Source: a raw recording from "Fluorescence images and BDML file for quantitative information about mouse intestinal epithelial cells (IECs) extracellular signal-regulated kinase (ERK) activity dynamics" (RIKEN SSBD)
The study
ERK activity was imaged in mouse small-intestinal epithelium, in a living mouse and in organoids, using the nuclear FRET sensor EKAREV-NLS. Organoids were filmed before and after adding TPA, EGF or a kinase inhibitor; only part of the collection is available.

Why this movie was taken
It tests EGF on organoids in Matrigel starved of EGF for 24 h and pretreated for 60 min with 1 µM PD153035, an EGFR inhibitor. Left, grey: sensor brightness (CFP+FRET), showing nuclei. Middle: FRET/CFP ratio, blue (0.90, lower ERK activity) to red (1.37, higher), dimmed by brightness; colours are not comparable with other movies, and colour outside nuclei does not report ERK. Channel order is inferred. Right: transmitted light, one plane. Fluorescence is a maximum projection of 3 planes 5 µm apart (ratio from the brightest plane); two-photon, 0.636 µm/pixel before downsizing. Frames are 60 s apart, 0 to 34.9 min. Frames 1-5 (0-4 min) precede EGF; frame 6 is black, marking the pause when 50 ng/ml EGF was added (timing inferred); frame 7 is at 5.9 min. Focus appears to shift early in each run; drift is uncorrected.

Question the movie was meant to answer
Does the nuclear ERK sensor ratio change after EGF is added to EGF-starved organoids pretreated with an EGFR inhibitor, and if so, when and in which cells?

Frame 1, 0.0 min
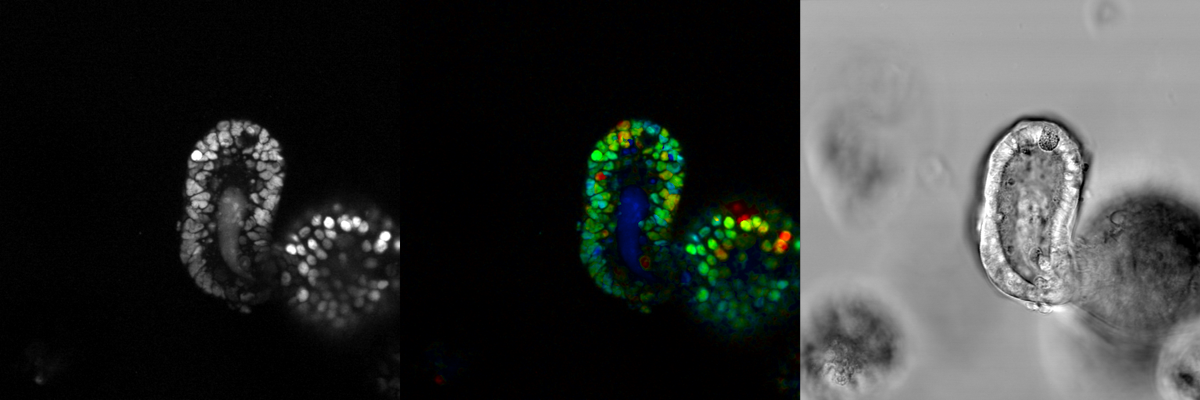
The finger-shaped body is probably a crypt-like bud: a single layer of columnar epithelial cells closed around a lumen, apical side inward and basal side facing the Matrigel. A rounder body touches its base, either the same organoid's main cyst or a neighbour. A large granule-packed cell sits in the bud tip, where the sensor image has a gap among the nuclei; it is probably a Paneth cell, which in crypts lies among stem cells and supplies them with Wnt and EGF-family ligands.

Normally, EGF binds EGFR on the basolateral membrane and drives Ras-Raf-MEK-ERK. Active ERK enters the nucleus and phosphorylates EKAREV-NLS, raising its FRET/CFP ratio. Here external EGF has been withdrawn for 24 h and PD153035 blocks the EGFR kinase, so the coming EGF asks whether any signal gets past that block.

Before EGF, ERK activity is uneven rather than uniformly off. Most bud nuclei report low to intermediate ratios, with scattered higher ones near the tip and along the walls, and a cluster of high nuclei lies in the round body. That residual activity could come from other receptors such as ErbB2 or MET, or from incomplete inhibition; one frame cannot tell. The low-ratio material in the lumen is not nuclear and says nothing about ERK.

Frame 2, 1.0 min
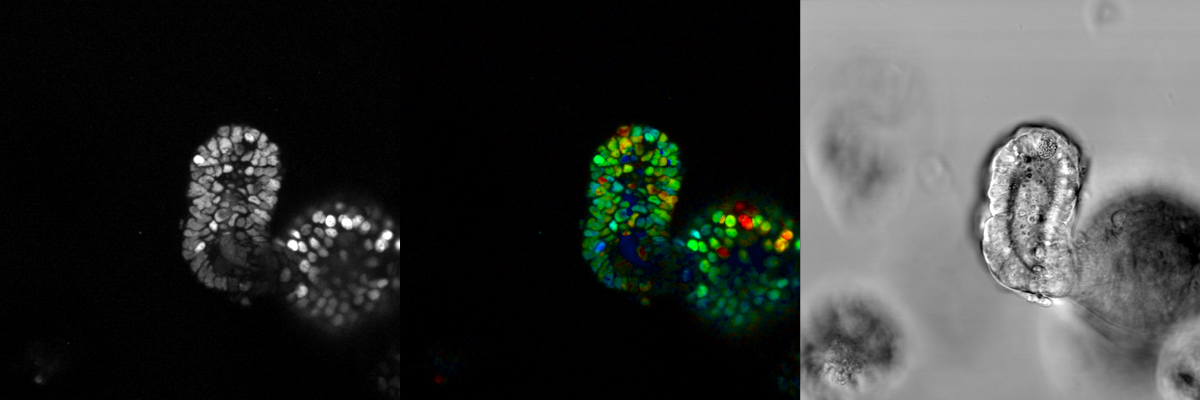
Signalling in the epithelium has not clearly changed in this minute before EGF. The section has moved toward one face of the bud, so nuclei of that curved wall now fill much of what was lumen. Cells could not migrate into the lumen in such numbers within a minute, so the new mid-bud nuclei, including a few with high ratios, are newly sampled cells rather than cells that switched ERK on.

Cells recognisable in both frames are more informative. High-ratio nuclei persist at the bud tip and in the wall of the round body, while most of their neighbours stay low to intermediate. That points to cell-to-cell differences in residual ERK activity lasting at least a minute, though two frames cannot separate steady activity from slow pulses. One more high nucleus in the round body could be a real rise or a change of plane.

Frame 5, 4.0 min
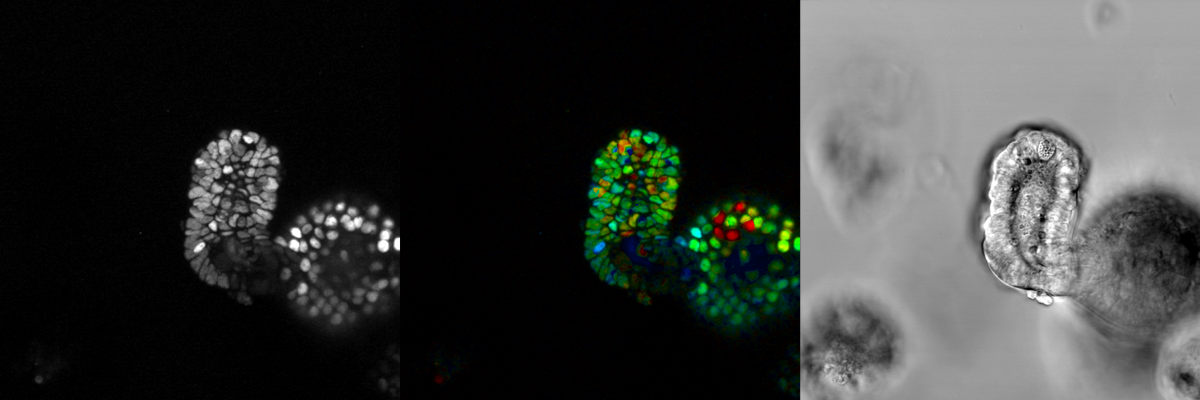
Before any EGF arrives, a small group of neighbouring cells in the round body appears to be raising its ERK activity. Two nuclei there stay high throughout. Around them, one goes from intermediate to high between 2 and 3 min, another turns high by 3 min, and a third follows at 4 min, making a cluster of about five. Nearby, a high nucleus fades and a pair further along the wall falls slightly, so activity rises and falls cell by cell. Small plane shifts could contribute, but the stepwise rise favours real signalling.

In other work on intestinal organoids, ERK pulses depended on EGFR and steadier activity on ErbB2. With EGFR inhibited, this cluster could reflect incomplete block, another receptor or local stress; the frames do not distinguish these.

The bud shows only scattered fluctuation, its tip keeping a few high cells beside the probable Paneth cell. The baseline is therefore mosaic and not flat, so a later rise in isolated cells would not by itself show an EGF response.

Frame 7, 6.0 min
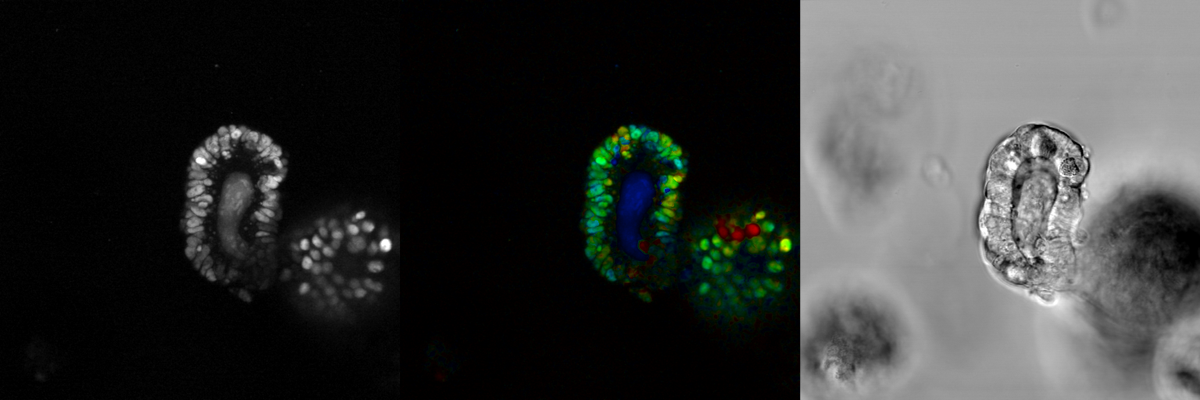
In the first frame after the EGF pause, the epithelium shows no general ERK activation. The optical section now passes through the middle of the bud, so its two walls are mostly represented by different nuclei than at 4 min and cannot be compared cell by cell with that frame. The section is closest to the one at 0 min, and there the bud read much the same: most nuclei low to intermediate, with a few higher ones near the tip. In the round body, a compact group of about four or five high nuclei sits where the cluster formed before EGF, so most of that activity cannot be credited to the added ligand.

In other epithelial cells, unblocked EGFR usually raises ERK within minutes. The absence of a shared rise fits PD153035 holding the receptor off, but EGF may also still be diffusing through the Matrigel.

The section also shows columnar cells with basal nuclei around a lumen filled with probable shed cells and mucus, whose low ratio says nothing about ERK.

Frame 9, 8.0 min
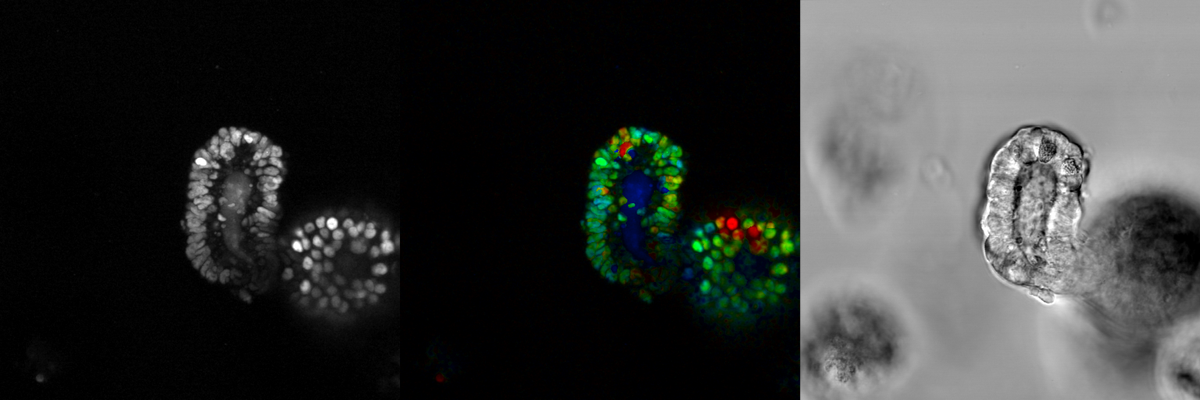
Two to three minutes into the recording after EGF, the epithelium still shows no shared ERK rise. Wall nuclei in the bud stay low to intermediate, and most of the round body's nuclei remain intermediate. This increasingly fits a blocked EGFR, though ligand delay in the Matrigel is not yet excluded.

The pre-EGF cluster in the round body persists, but its membership is changing. Three or four of its members are still high at 7 min, and by 8 min one at the bud-facing side has begun to ease. A bright nucleus among them, steadily intermediate up to 4 min (ratio about 1.15), now reads at the top of the scale. It is the clearest cell whose ERK rises across the EGF addition. Its neighbours were already rising before the ligand, however, so it may simply be the next cell in that local activity.

Near the bud tip, a large nucleus-like patch on the apical side reads high at 7 and 8 min. Sensor at much the same place was already intermediate-high at 4 min, before EGF. The patch meets low-ratio signal along a sharp edge, so overlapping cells may contribute, and earlier EKAR-type sensors also respond to CDK1 before division (PMC12616953); its ratio is weak evidence about EGF.

The shift also reveals the round body's nuclei ringing a dark centre, probably a cyst lumen.

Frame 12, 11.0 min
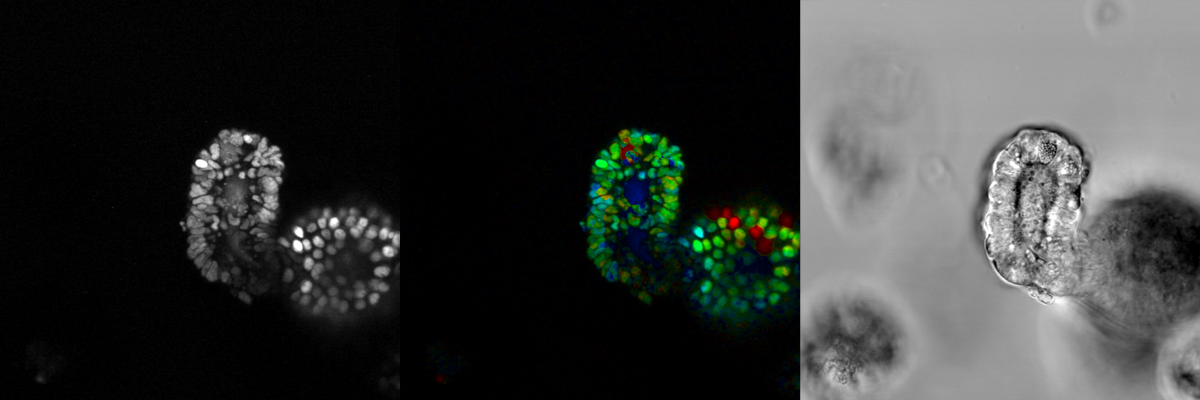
About five minutes after imaging resumed there is still no shared ERK rise, and the bud's high cells are becoming fewer. The section has moved back toward the one filmed just before EGF. Nuclei reading about 1.2 or above now cover roughly a tenth of the bud's nuclear area, against about a fifth at 4 min. New cells keep entering the section, so part of this could be sampling, but it runs against an EGF response and fits largely blocked EGFR.

The round body keeps about five high nuclei, yet they are no longer the same ones. At least one member of the pre-EGF cluster eases toward intermediate between 9 and 11 min, and others probably do. Its bright neighbour that rose across the pause stays high, and some outer and luminal-side high nuclei are newly sampled. ERK is therefore turning on and off cell by cell within a persistently active patch.

At the bud tip, the high apical patch beside the probable Paneth cell dims and breaks into adjoining high and low areas by 11 min. No condensed chromosomes or division appear. Overlapping cells or dim, non-nuclear sensor signal coming into the section explain this more simply than a change in ERK.

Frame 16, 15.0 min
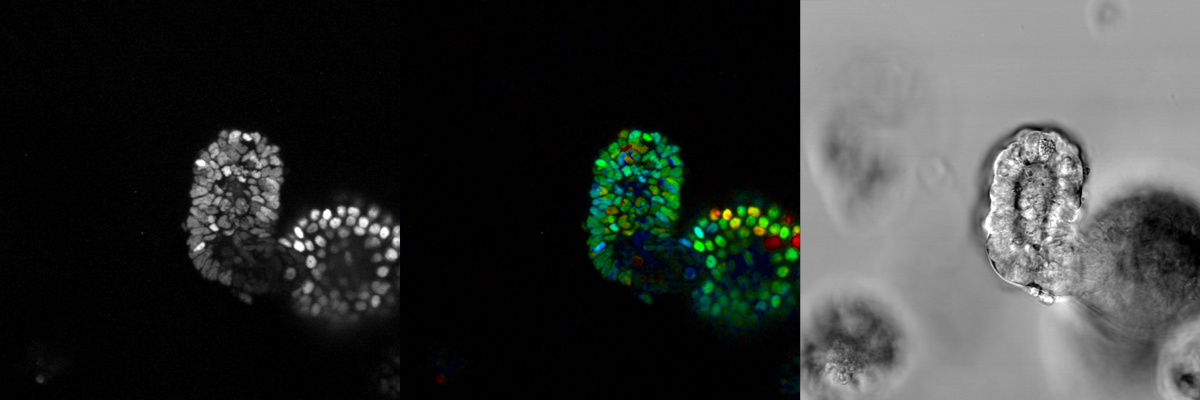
Some cells in the round body's active cluster are now losing ERK activity, the opposite of an EGF response. Two recognisable nuclei, still high at 12 min (about 1.36), ease through about 1.3 to intermediate-high, about 1.24, by 15 min, and a neighbour at the outer edge eases more slowly. One of the two is the nucleus that rose across the EGF pause, so its activity was a pulse lasting several minutes. The gradual fall suggests dephosphorylation of the sensor as ERK switches off, although the focal plane is also shifting. A large, dim nucleus on the luminal side and another further along the wall stay high, so the decline is cell by cell.

The bud has also become quieter than before EGF. The section now closely resembles the one at 4 min. Among bud nuclei recognisable in both, the typical ratio has dropped from about 1.12 to 1.09, with roughly half falling clearly and hardly any rising. Slow EGF diffusion is becoming a weaker explanation than EGFR block for the missing response, about nine minutes after imaging resumed. The fall itself could be continuing inhibition, the end of baseline pulses, or an effect of the addition.

At the bud tip, the patch of mixed high and low ratio beside the probable Paneth cell shrinks as the section moves and says little about ERK.

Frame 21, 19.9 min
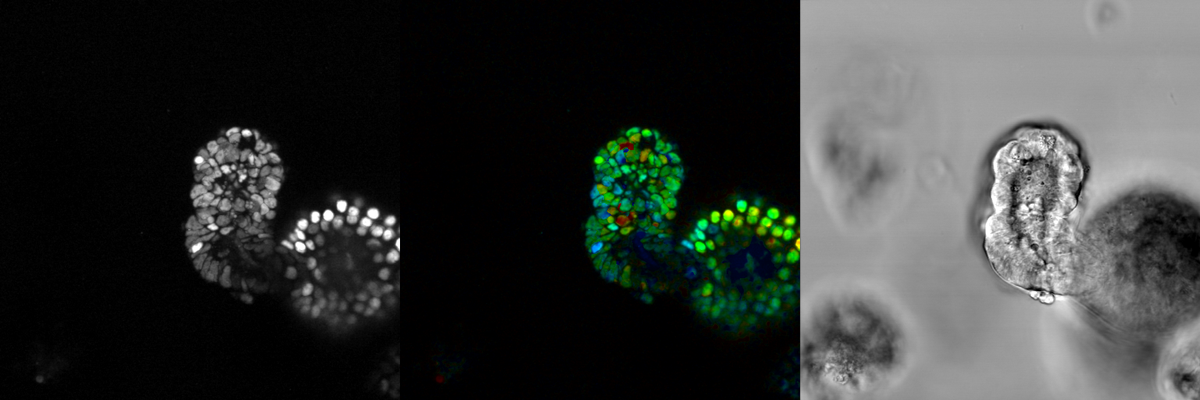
The round body's active cluster continues to wind down, so about 14 min after imaging resumed its cells are still moving opposite to an EGF response. Along its outer wall, high nuclei ease through intermediate-high toward intermediate over several minutes, and a strongly high nucleus further along the wall falls by 19 to 20 min. Hardly any strongly high nuclei remain there. This is probably ERK switching off and phosphatases resetting the sensor. The large luminal nucleus breaks up into patchy signal at 17 min and then fades from view, so its loss may be a plane change.

In the bud, one large rounded body beside the lumen, in the half away from the tip, goes from intermediate-high to high by 17 min and begins easing by 20 min. Most of its neighbours do not follow, which suggests a local pulse, CDK1 activity before division, or newly sampled material. Most wall nuclei remain low to intermediate and those that can be followed do not change on average, favouring effective EGFR block.

The tip's mixed-ratio patch persists almost unchanged, as expected of weak or overlapping signal around a probable Paneth cell.

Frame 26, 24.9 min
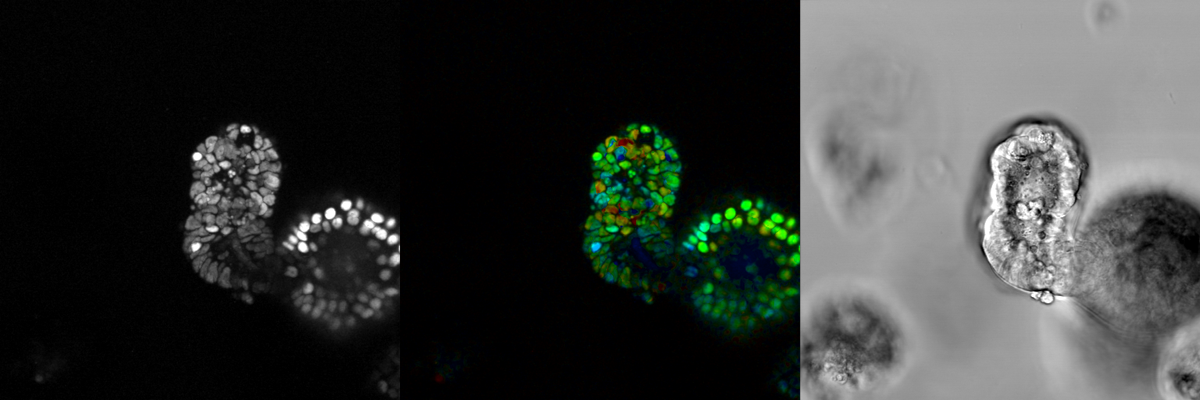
The two parts of the epithelium are now diverging. In the round body, the pre-EGF cluster finishes winding down: most of its outer nuclei settle at intermediate ratios by 24 to 25 min, though a few remain somewhat higher, consistent with ERK switching off and the sensor being dephosphorylated.

The bud is instead recovering from its quiet phase. From about 21 min its nuclei drift upward, and between 20 and 25 min about a third of those that can be followed rise clearly while very few fall. Most keep their brightness, so refocusing alone does not explain it. The typical bud ratio returns from about 1.10 to 1.12, close to its value just before EGF, with some cells around the tip and along the walls reading intermediate-high and low neighbours persisting between them. A slow, patchy rise so late is unlike a typical unblocked EGF response. It could be weak signalling past PD153035, another receptor or ordinary local fluctuation.

The high rounded body beside the lumen eases further, and a second high patch appears next to it at about 22 min and shrinks by 25 min. Both lie near a bright luminal clump that sharpens in transmitted light. They may therefore be shed or extruding cells, whose ratio is a poor guide to ERK. The probable Paneth cell stays granule-packed, with no visible discharge.

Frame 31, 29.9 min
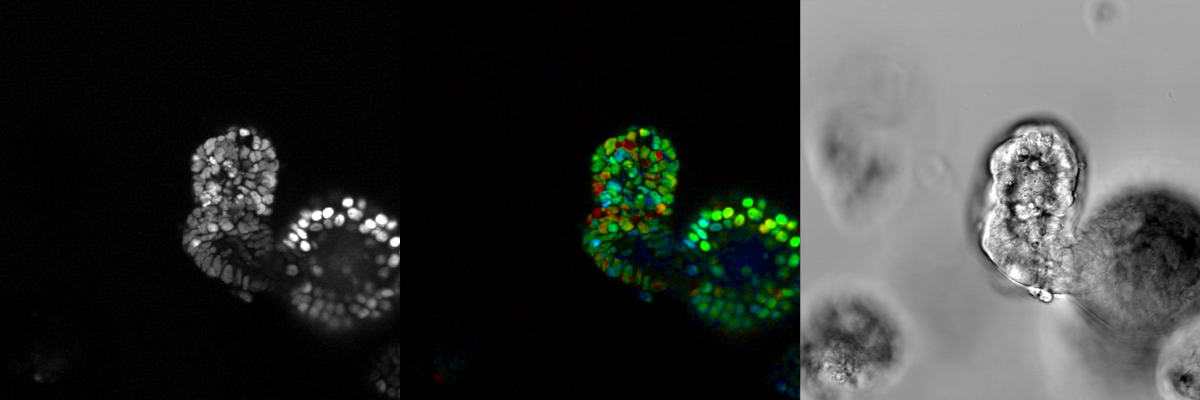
A small subset of bud cells is now clearly raising ERK activity, concentrated around the neck. On the neck wall facing away from the round body, a nucleus jumps from intermediate to high at about 26 min, and a high pair is there by 28 min. Further toward the tip on the same wall, another nucleus climbs from intermediate-high to high by 30 min. On the opposite wall a nucleus, intermediate until 24 min, climbs stepwise to a peak at 28 to 29 min and has begun to ease by 30 min. One cell near the tip also rises and stays high. These nuclei keep their positions and brightness while the ratio climbs, which makes real signalling more likely than refocusing for them.

The typical bud nucleus does not change over these five minutes, and low-ratio cells persist directly beside the high ones. This is a mosaic response more than 20 min after imaging resumed, not the prompt, shared rise expected from open EGFR. Weak signalling past PD153035, ErbB2 or MET input, or local mechanical or extrusion stress at the neck could each explain it; without an EGF-free control, the movie cannot choose.

The round body stays mostly intermediate, with one or two nuclei edging up, so the late rise is mainly in the bud.

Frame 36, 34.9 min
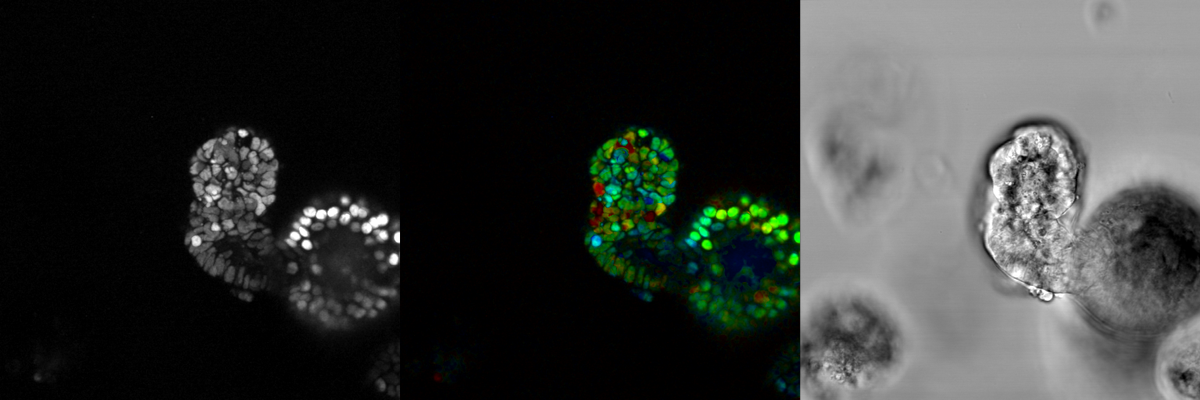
The late ERK rise in the bud has not spread. It persists mainly in a few neck cells, while other bud cells hold steady or return toward intermediate ratios. On the neck wall facing away from the round body, high nuclei remain in place to the end, although individual cells there become harder to follow. On the opposite neck wall, the nucleus that peaked earlier settles at intermediate-high. A high cell near the tip also falls, but it dims at the same time, so it is partly leaving the section. This mix of sustained and transient activity resembles the mosaic before EGF more than a propagating response, and is probably local input or weak signalling past the inhibitor.

Just below the neck, a compact, bright nucleus keeps a low ratio of about 1.0 throughout. A matching nucleus was there in the baseline, so this is probably one persistently ERK-quiet cell. Its gradual brightening here fits better focus, with no division or extrusion seen.

The round body stays mostly intermediate, with one or two high nuclei on the wall farthest from its former active cluster. Nearly 29 min after imaging resumed, no shared ERK activation has appeared, consistent with PD153035 blocking most EGF signalling. Without controls, the late neck activity cannot be attributed to EGF.

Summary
EGF normally activates EGFR and drives Ras-Raf-MEK-ERK; nuclear ERK then raises the EKAREV-NLS ratio, and phosphatases lower it again. Here PD153035 should stop this cascade at the receptor. Before EGF (0-4 min), the starved epithelium was already mosaic: most nuclei read low to intermediate, with a few high at the bud tip, while a cluster of neighbouring cells in the round body grew to about five high nuclei. After EGF (from 5.9 min), no shared rise followed. The round body's cluster persisted to about 11 min with changing membership, then wound down cell by cell; hardly any strongly high nuclei remained by 19 min. The bud became quieter than before EGF by 12-15 min, then recovered from about 21 min to roughly its starting level. By 28 min a few strongly high cells gathered around the neck, and some stayed high to 34.9 min without the activity spreading. Focus drift sampled different cells over time, so only nuclei that kept their positions, or similar sections, support real changes.

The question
The movie answers partly. It shows no prompt, tissue-wide ERK response to EGF. In the section at 15 min, which closely matches that at 4 min, recognisable bud nuclei had fallen from about 1.12 to 1.09, with about half clearly lower. One round-body nucleus did rise across the addition, from about 1.15 to the top of the scale by 7 min, and fell again from 13 min; it sat in a cluster already rising before EGF. The ratio rises later in the bud, modestly in many cells from about 21 min and most strongly in a few at the neck between 25 and 28 min. This fits effective EGFR block, and in another organoid of the collection, cultured with a Wnt activator, the same inhibitor was followed by a clear fall in high ratios within about ten minutes. The movie alone does not prove the block. There is no inhibitor-free EGF or vehicle control, the section moved across the EGF pause, and the baseline fluctuates, so whether EGF drove the single early rise or the late neck rise remains undecided.

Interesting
1. Neighbouring round-body cells were active together before EGF despite the inhibitor, with cells joining and leaving until the patch faded. This could reflect a shared local cue or another receptor. A dying cell is one candidate, but in human colon monolayers ERK waves around dying cells disappeared under an EGFR inhibitor (PMC9499537), which makes it less likely here. The cluster is clear; its cause is not. Test with ErbB2, MET or MEK inhibitors and a cell-death marker.

2. The bud appears increasingly indented at the neck on the side facing the round body, where late ERK activity gathers. Tension or crowding might activate ERK there, but the focus drifts in the same period and could exaggerate the indentation; confidence is low. Test with full z-stacks, a myosin reporter and blebbistatin.

3. A bright nucleus just below the neck has a low ratio, about 1.0, at 1-4 min, and a matching nucleus is there, still low, to 34.9 min. It passes out of the section soon after EGF, so continuity rests on position. Such stability argues against brief condensation before division. It could be a differentiated, ERK-quiet cell, or a damaged one whose sensor no longer responds; confidence is moderate that it is one cell, low on identity. Test with longer imaging, lineage staining and cleaved caspase-3.

